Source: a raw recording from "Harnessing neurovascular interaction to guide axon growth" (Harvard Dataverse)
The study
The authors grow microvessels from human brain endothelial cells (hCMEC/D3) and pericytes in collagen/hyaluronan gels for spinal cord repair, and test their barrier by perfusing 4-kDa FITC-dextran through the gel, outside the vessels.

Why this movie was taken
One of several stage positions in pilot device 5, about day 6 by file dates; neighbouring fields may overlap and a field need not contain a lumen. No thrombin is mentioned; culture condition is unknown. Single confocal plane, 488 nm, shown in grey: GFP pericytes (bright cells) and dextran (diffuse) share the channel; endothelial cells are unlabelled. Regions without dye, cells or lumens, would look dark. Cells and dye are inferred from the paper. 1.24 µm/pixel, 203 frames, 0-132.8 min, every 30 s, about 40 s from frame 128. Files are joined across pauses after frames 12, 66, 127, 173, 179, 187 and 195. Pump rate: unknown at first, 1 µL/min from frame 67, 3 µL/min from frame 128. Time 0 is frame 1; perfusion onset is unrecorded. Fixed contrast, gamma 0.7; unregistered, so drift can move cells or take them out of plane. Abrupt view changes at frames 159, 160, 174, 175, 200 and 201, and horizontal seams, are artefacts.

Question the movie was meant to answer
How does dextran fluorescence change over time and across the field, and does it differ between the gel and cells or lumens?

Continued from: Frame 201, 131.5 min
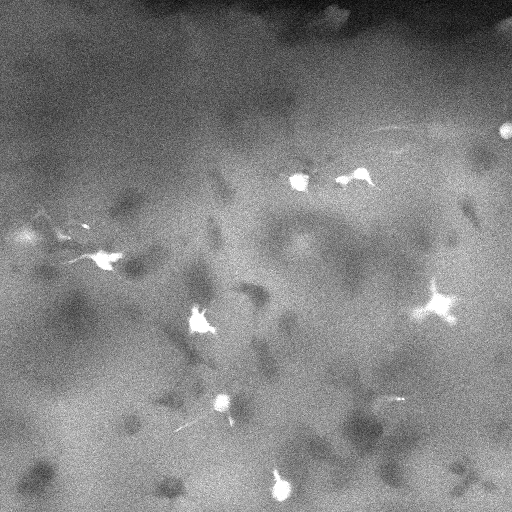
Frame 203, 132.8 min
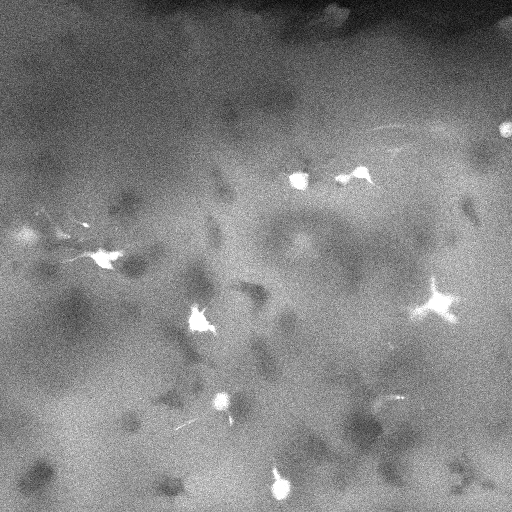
The gel ends the recording near dextran steady state: the matrix gains or loses no signal beyond flicker. Dye-poor compartments have not filled, including the curved central one, which keeps its tapering tip, so exclusion probably continues. After more than two hours that fits intact endothelial cells, but without a traced lumen it does not measure vessel barrier function.

The pericytes stay anchored and shift slightly together toward the dark upper edge, mostly in the last frame. In that same frame the lower pericyte's long process loses its stretch nearest the body while its far end remains, so the plane has probably left part of the process; retraction would normally shorten it from the tip. The slanted compartment below the rounded pericyte and the branched one near the lower right edge blur, while the right-hand cell's lower left arm and the curved process above the lower right compartment sharpen. This mix supports the creeping focus I suggested at 130.2 min, rather than leakage or remodeling.

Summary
In this model, 4-kDa dextran supplied outside the vessels moves through a porous collagen/hyaluronan matrix, while intact cell membranes, and any sealed lumens, should exclude it. Times are frame labels; recorded intervals place 17.1, 42.7, 60.5, 83.5 and 100.6 min at about 15, 35, 53, 79 and 97 min. At 0 min the matrix held little detectable dye, and GFP pericytes supplied most of the signal. Dextran became detectable in the upper left between 5.9 and 8.5 min and reached the whole field by 17.1 min. Uptake then slowed but did not plateau: the right still gained 28% from 43.4 to 60.5 min and 17-19% from 83.5 to 100.6 min. The nominal change to 3 µL/min brought no acceleration. A surge from about 118 to 124 min then raised the lower left by about a quarter and the right by about 60%, and the new level held to 132.8 min. Three neighbouring fields surged together, so delivery to the device probably changed.

Dye-poor compartments, probably unlabelled endothelial cells, emerged as the matrix brightened and stayed darker than it through 132.8 min. Pericyte bodies kept their arrangement and drifted together. The imaged plane crept throughout toward the depth seen at 113.7 min, which explains most changes in their processes; brief views of other depths showed that the cells are layered.

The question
This movie answers the question partly. Matrix fluorescence rises from one side, strongly at first, then slowly, then in a late surge. The upper left is first but settles at under half the lower left's signal, so gel depth, illumination or local dye capacity must contribute. The right narrows the gap in proportion through 113.1 min and in absolute terms mainly during the surge; the upper edge stays darkest, perhaps from a boundary or poor illumination. Gel and dye-poor compartments clearly differ: from about 40 min the well-defined ones hold a nearly constant 40-75% of the nearby matrix signal, even through the surge. Brightening in proportion, without lag, is what out-of-focus dye would give, though very fast entry is not excluded. No lumen is traced, so the comparison with lumens, and therefore vessel barrier function, is unanswered. That matters because hCMEC/D3 monolayers are only moderately restrictive (PMC7449095). Pauses, focal changes and uncalibrated intensity prevent reliable concentrations.

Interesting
1. The surge at about 118-124 min comes with no listed pump change, but all four fields also start drifting the same way around then. Confidence is high that it is device-wide, moderate that it is dye delivery. Logged flow and pressure, and a reference dye in the inlet, would identify the cause. The gain also means the gel had not been near its final concentration before.

2. The central pericytes appear bridged at 0 and 60.5 min, the link fades and drops almost to background across the device shift at 82-83 min, and a gap shows at 100.6-132.8 min while their bodies stay about 75-78 µm apart. Focal change is much likelier than loss of a contact; confidence in true separation is low. Repeated z-stacks, with a no-perfusion control, would decide.

3. An angular body at the dark upper edge, not evident at 0 min, appears as the dye arrives (by 17.1 min) and thereafter brightens at nearly the same level as the adjoining gel. It is probably an island of dye-filled gel or another dye-permeable structure, with no sign of accumulation beyond the matrix as uptake by a cell would give. Confidence is moderate; a z-stack with transmitted light or collagen reflection would show what it is.

